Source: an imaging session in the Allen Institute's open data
# Two sets of deep visual cortex neurons take turns, one for the picture and one for the gap

When a familiar picture blinks on and off in front of a mouse, the excitatory neurons deep in its primary visual cortex might be expected to blink with it. In this recording about half did. Another quarter did the reverse and were most active in the grey gaps between pictures. These gap cells tended to be larger and produced as much calcium activity as all the picture-driven cells together. A handful of them dominated when the screen stayed blank, and a few kept signalling which picture had just vanished.

The mouse also stopped working after 11 minutes of a one-hour task, while its pupil went on swinging between narrow and wide. That accident separates two things that usually go together. Picture responses roughly doubled with arousal, and the picture code survived the loss of interest in the task.

## The circuit and the experiment

Primary visual cortex receives the eye's signals through the thalamus, mainly in layer 4. Layer 5, just beneath, is a major output stage. Some of its pyramidal neurons talk to other cortical areas, and a generally larger kind sends axons to the midbrain and brainstem. The 88 cells described here lay in one plane 375 micrometres deep, probably in upper layer 5 near its border with layer 4.

The mouse, a 133-day-old female from the Allen Institute's Visual Behavior project, made the calcium indicator GCaMP6f in its excitatory neurons. A two-photon microscope imaged them 31 times a second. "Activity" below means firing inferred from rises in fluorescence, which favours bursts over single spikes. The surrounding mesh of axons and dendrites, the neuropil, gives its own signal. That signal was removed from each cell and is treated separately.

The head-fixed mouse stood on a running disc. One of eight natural pictures flashed for 250 milliseconds, followed by 500 milliseconds of grey, and repeated about a dozen times before another replaced it. Licking after a change earned water. The mouse knew these pictures from 22 earlier sessions. The hour held 4,601 flashes and 329 changes, and 210 scheduled flashes were left out. Five minutes of grey came before and after, and ten repeats of a 30-second film ended the session.

## Picture cells and gap cells alternate

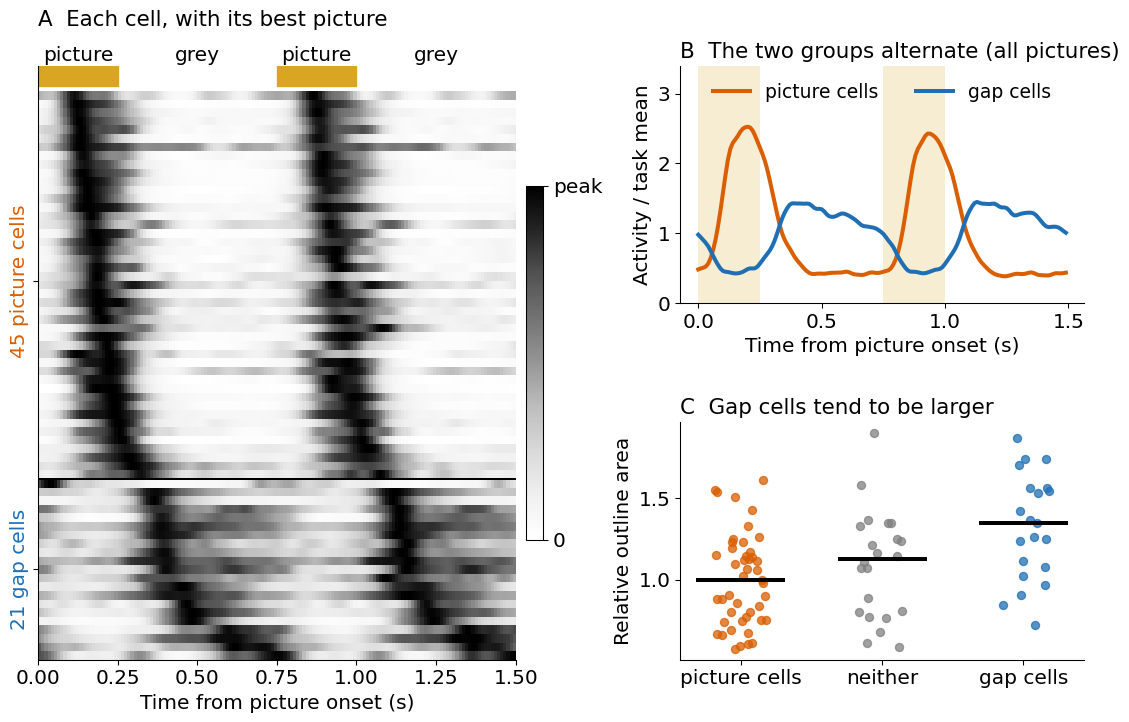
Forty-five cells (51%) were reliably more active during the picture than during the grey. These picture cells reached half their peak a median of 90 milliseconds after picture onset and peaked at 180 milliseconds. Twenty-one cells (24%) were reliably more active during the grey. These gap cells peaked a median of 150 milliseconds after the picture disappeared, and a few peaked much later. During the picture their activity was about half as high. The remaining 22 cells had no clear preference.

Although outnumbered two to one, gap cells supplied 46% of the summed activity during the task, against 43% from picture cells. Their outlines were a median 34% larger in area. Busier cells had larger outlines in general, however, and at equal activity the difference shrank to about 15%. The sizes overlapped, and the two groups were intermingled across the field.

The roles were stable. All 21 gap cells and 42 of 43 picture cells identified in the first half of the task leaned the same way in the second. Brain movement locked to the flashes was negligible. Nor were gap cells created by removing too much neuropil signal, since 19 of the 21 still qualified when very little was removed.

Gap activity probably has two sources. Some cells are held down by the picture and released when it ends, most likely by local inhibitory neurons. Others need a picture to disappear in order to fire. Only 12 of the 21 were less active during a flash than during an omitted one, so suppression cannot be the whole explanation.

Electrode recordings in the same task have found picture-suppressed neurons that become more common with depth and fire more at rest (Nitzan and Buzsáki, 2025). This session adds a tentative link to cell size. My guess is that many gap cells are the large layer 5 neurons that project below the cortex. No axons were traced, and larger, brighter cells also show their calcium signals more readily.

## Some gap cells carry a trace of one particular picture

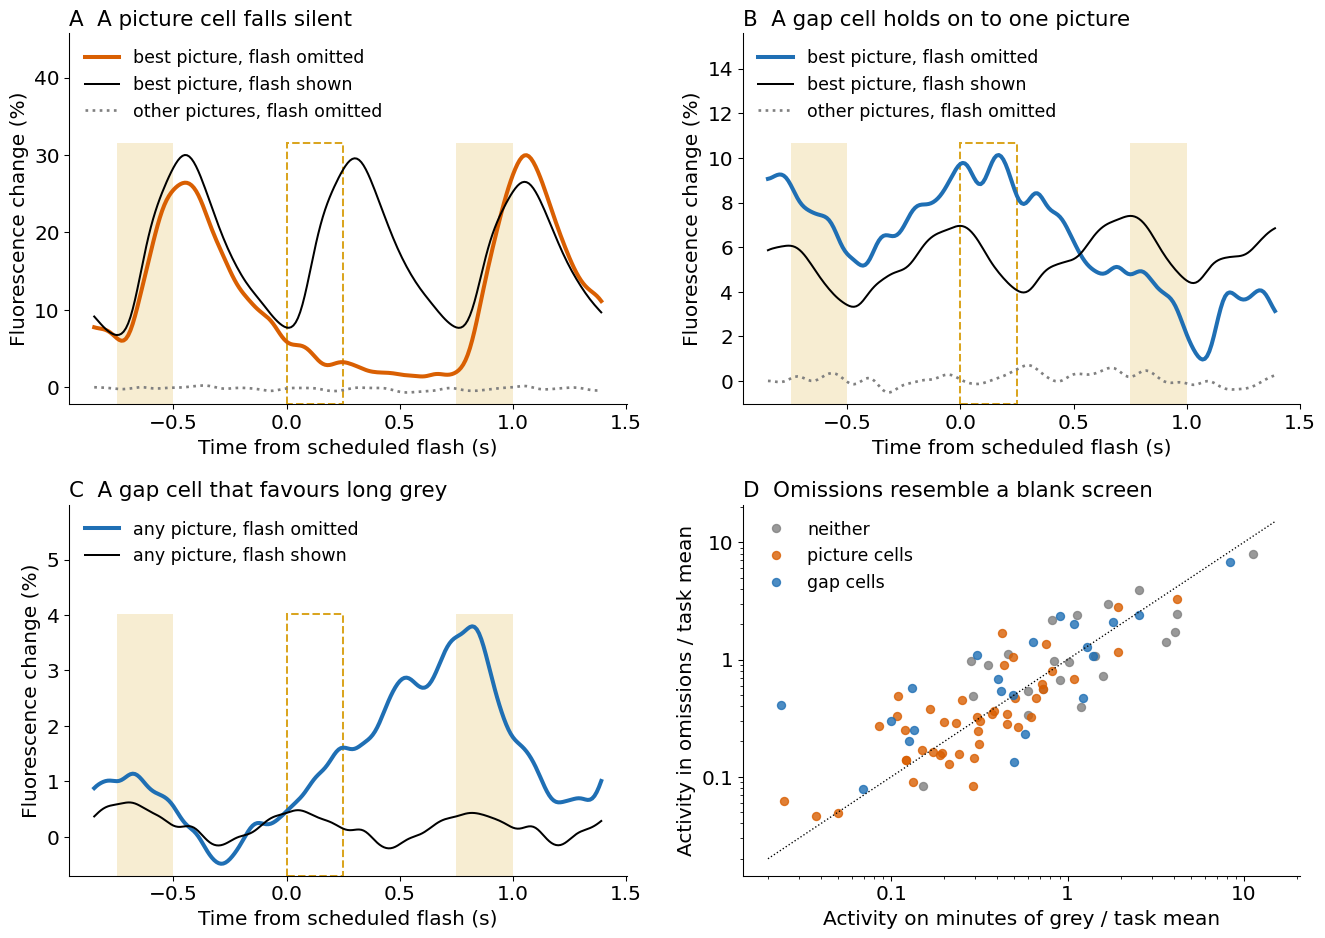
Picture cells were specialists. On trials not used to choose it, a cell's best picture drew a median 56% of its response, where equal treatment of all eight would give 12.5%. In the nine strongest responders the share was 74 to 99%. Every picture was the favourite of at least two cells, and the population identified the picture on 83% of single held-out flashes. When its favourite was omitted, a typical strong picture cell simply went quiet (panel A).

Gap cells were broader, with a median share of 29%. Yet 16 of the 21 distinguished among the pictures, and four gave more than half their response to one. The picture-suppressed neurons in the electrode study showed no significant picture preference, but gap cells are a more mixed group. The three that most preferred a blank screen, the closest match to those neurons, had no single favourite either.

Two of the selective cells behaved paradoxically. Each was active almost only while one particular picture was being repeated, yet its fluorescence fell while that picture was actually on the screen. It rose in the following grey. If the next flash was omitted, fluorescence stayed high until about 0.7 seconds after the picture had gone, then faded (panel B, a noisy average of 24 omissions). Left alone, the calcium signal would have halved in about a quarter of a second, so these cells were probably still being driven.

Across omissions, gap cells identified the vanished picture 26% of the time at 0.5 to 0.8 seconds after it ended, twice the chance level. By about 1.1 seconds this had dropped to 17%. Picture cells were near chance in the earlier window, at 13%. A more sensitive estimate of firing, which also smears more in time, gave 30% for gap cells and 26% for picture cells, so the trace may not belong to gap cells alone.

In the cell shown, the trace also accumulated. Its response after the fifth to eighth flashes was two to seven times that after the first, depending on the measure. Gap cells as a group showed a 1.4-fold build-up, but that did not hold on every measure.

The simplest mechanism is an afterimage. A repeated picture adapts the visual pathway, so that plain grey acts like a faint negative of it. A cell tuned to that negative would be suppressed by the picture, excited by its removal, and excited more after several repeats. Cortical reverberation is another candidate: flashed gratings are known to leave a late, orientation-selective response in mouse visual cortex lasting about two seconds (Funayama and colleagues, 2015). Either could help the animal compare one picture with the next, but this session does not show that it does.

## A missing picture uncovers the resting circuit

Only three to six cells, depending on the measure, were significantly more active during an omission than in the ordinary gap just before it, by factors of two to seven (panel C shows one). They might be taken for detectors of a broken expectation. However, all of them were also 1.8 to 11 times more active during the minutes of blank screen than during the task, and on a blank screen no flash is due.

The same rule held across the population (panel D). How a cell's activity changed on the long blank screen predicted how it changed during an omission, with a rank correlation of 0.79. Within about a second of the last picture, the circuit already resembled its resting state. Release from the influence of the pictures is enough to explain this, and no prediction is needed. The electrode study likewise found that visual cortex ramps through an omission without marking the moment when the picture was due.

That resting state belonged largely to a few gap cells. The group supplied 63% of the activity on the blank screen, against 15% from picture cells, but just five cells supplied nearly half. Fourteen of the 21 gap cells were actually quieter than in the task, and the group's total barely changed. Its share grew because picture cells fell away, the nine strongest to a median 12% of their task activity.

During the task, picture cells sharing a favourite fluctuated together from flash to flash more than other pairs did, with correlations of 0.07 against 0.02. The partnership appeared only while that favourite was being shown, and on the blank screen both kinds of pair stood at 0.02. It probably reflects shared visual drive. There was no sign that the resting circuit replayed the pictures, although cells this quiet could easily hide replay.

Rest also differed before and after the task. Summed activity was 1.4 times higher on the final blank screen than on the first. The pupil was 24% wider by then, so this need not be an effect of the hour of pictures.

## Arousal lifts picture cells but divides gap cells

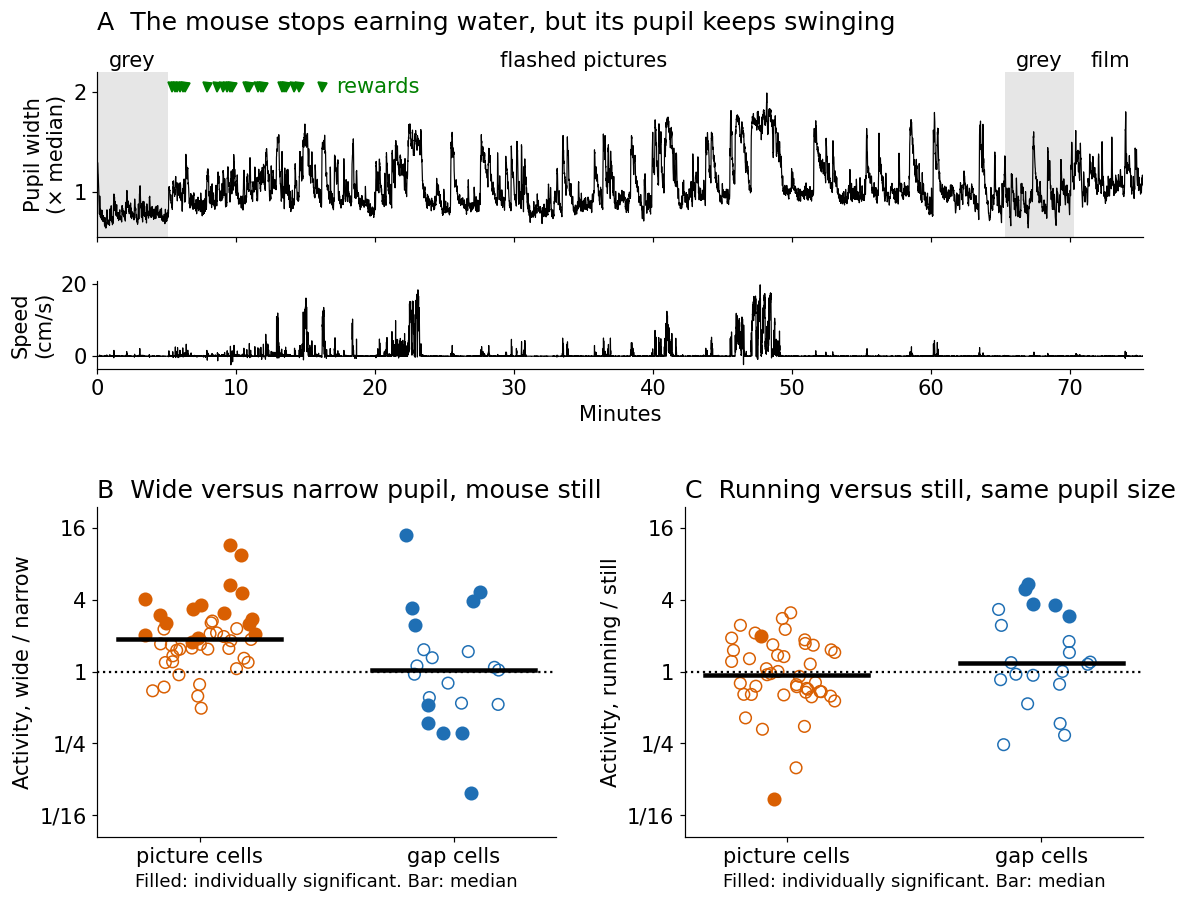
The mouse ran during only 9% of flashes, but its pupil widened repeatedly while it stood still. With the mouse still and the pictures matched, picture cells were a median 1.9 times more active on the third of flashes with the widest pupil than on the third with the narrowest. Thirty-nine of the 45 moved in that direction. Sixteen rose significantly and none fell significantly. The gain ranged from 1.4-fold, measured directly from fluorescence, to 2.5-fold when only larger calcium signals were counted. It stayed at 1.6 to 1.8 after allowing for eye position, brain movement or time in the session. Identification of the picture improved from 78% to 89%.

Running doubled the responses of picture cells, but that rise came with the accompanying arousal. Against still periods with an equally wide pupil, running added nothing measurable.

Gap cells followed no common rule. A wide pupil significantly raised five and lowered five. Compared with all still periods, running raised eight and lowered four. At equal pupil size it still raised five, but the median gap cell changed little, and with so few running bouts the two groups could not be told apart. Two large gap cells were active both in quiet rest and in running, and least active when the mouse was alert but motionless.

Pupil size is known to track the activity of noradrenaline and acetylcholine fibres in cortex (Reimer and colleagues, 2016). These transmitters could raise the gain of picture cells while also suppressing the slow, bursty firing of quiet rest on which some gap cells may depend. That is an inference. A wider pupil also admits more light, which may contribute to the gain.

## The cortex keeps registering changes that the mouse ignores

Leaving aside five free rewards, the mouse caught 18 of 37 changes in the first 11 minutes and none of the following 287. It had not simply dozed off: its median pupil size was almost the same before and after it quit.

The cells' picture code held up. They identified the picture on 80% or more of flashes both while the mouse worked and afterwards. Picture cells responded 1.4 times as strongly to a changed picture as to the preceding repeat while it worked, and 1.2 to 1.5 times afterwards. For the neuropil the factors were 2.6 and 2.1. The failure to respond therefore probably arose beyond this circuit, in motivation or decision.

The balance between the groups did shift. At equal pupil size, picture cells were together about 1.4 times as active while the mouse worked as afterwards, and gap cells only 0.6 times. Engagement may tilt the circuit towards the picture, but the working period came first, so the passage of time could equally be responsible. It was also short and mediocre, and a fully engaged cortex might look different.

Repetition affected the neuropil and the cell bodies differently. The neuropil response dropped to 45% by the second flash of a picture and stayed near there. Picture cells viewing their favourite kept roughly 90 to 110% of their first response through the fifth to eighth flashes, while their weak responses to other pictures fell by a quarter or more. A measure that retains more neuropil signal put the favourite at 56%, so the exact amount is uncertain.

One reading is that a new picture briefly recruits broad, weak activity that adapts at once, while the best-matched cells carry on. The circuit would then report both that something has changed and what is there now. Other work has found excitatory responses in the upper layers to be sparser for familiar pictures than for new ones (Garrett and colleagues, 2020), but without new pictures this session cannot credit its sparseness to learning.

## A film reshuffles the active cells

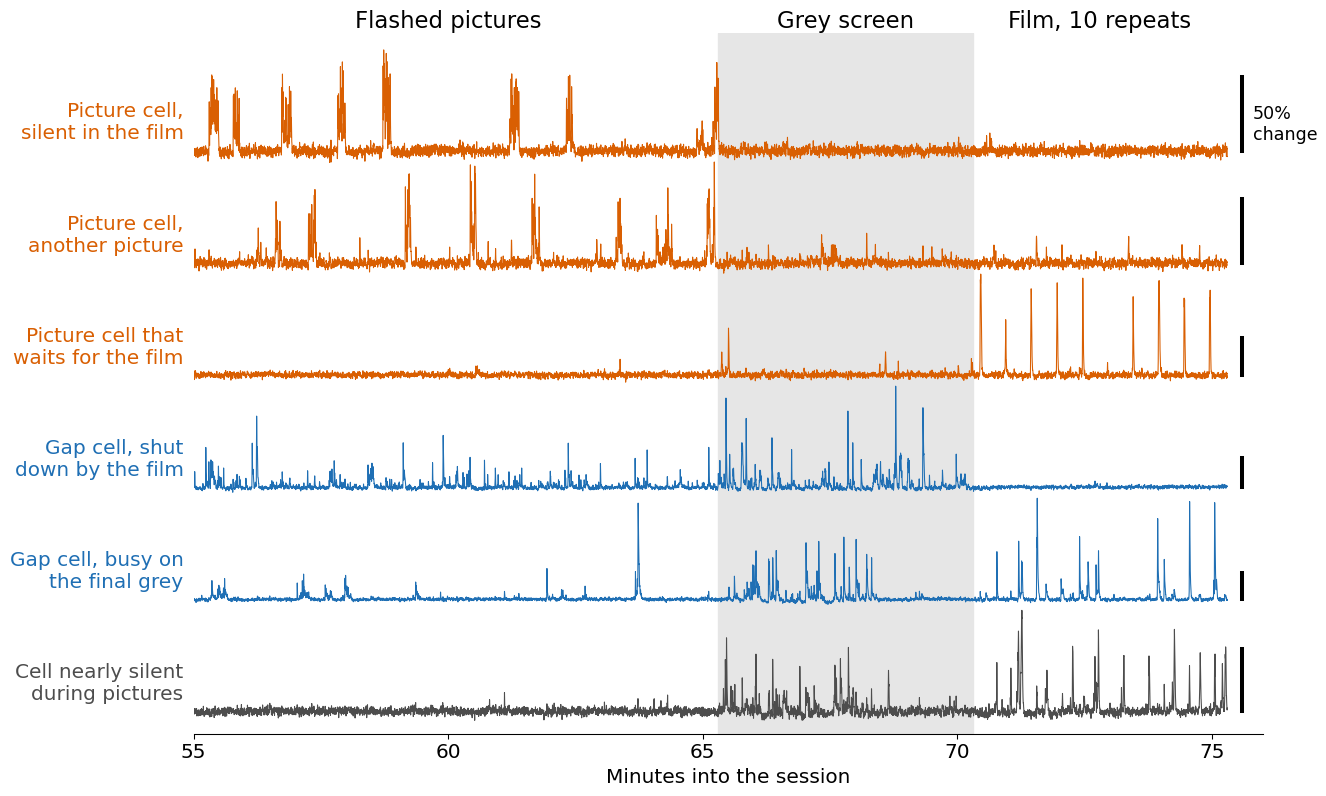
How active a cell was in the last five minutes of pictures said almost nothing about how active it would be in the film, with a rank correlation of 0.07. The first and last five minutes of pictures, though much further apart in time, agreed at 0.48, so slow drift is an unlikely cause.

Five of the nine strongest picture cells dropped below a tenth of their task activity during the film. Two cells that had been nearly silent for the whole hour became 26 and 34 times more active, firing at the same moments on most repeats. Sixteen cells followed the film reliably, with a correlation above 0.3 between repeats, and twelve of them were picture cells. Gap cells missed that mark, but several also fired at recurring moments, and the typical gap cell was as reliable as the typical picture cell.

Narrow tuning is the probable cause of the reshuffle. Eight pictures and half a minute of film are small samples of the visual world, and each matches a different handful of cells. A cell that is quiet for an hour can be healthy and precisely tuned.

## The most unusual cells

The most active cell of the whole task, a large gap cell, was suppressed by every one of the eight pictures. Its activity during a flash was 13% of that in the gap. It was busier still on the blank screen. When the film began, its activity fell to 1% of that level for the five minutes of film (fourth trace above). It effectively signals that nothing is on the screen, as a cell with steady internal drive and broadly tuned inhibition would.

Three other large gap cells erupted together about a minute after the longest spell of running ended, once the pupil had narrowed. For 15 seconds they ran at 17 to 53 times their average activity while most picture cells stayed quiet. This was a single episode, and a rebound from the long period of arousal is only a guess.

One cell in neither group, whose outline includes a bright dendrite, produced 40 large, mostly isolated calcium transients over the session, each roughly doubling its fluorescence. They occurred during pictures, grey and film alike. On average the pupil widened by 11% over the two seconds leading up to them, although more than a third came without any widening. Layer 5 neurons in this area are known to fire bursts when input to their upper dendrites coincides with input near the cell body (Shai and colleagues, 2015). A surge of arousal might supply such a coincidence, though no voltage was recorded here.

## What this suggests about deep visual cortex

In this one plane of one mouse, deep visual cortex carried two interleaved messages. Sharply tuned cells reported what was on the screen, more strongly when the animal was alert, and went on doing so after it stopped working. Busier and somewhat larger cells reported that a picture had gone, and sometimes which one. Whether these two messages leave the cortex along different pathways is the main question the session leaves open.

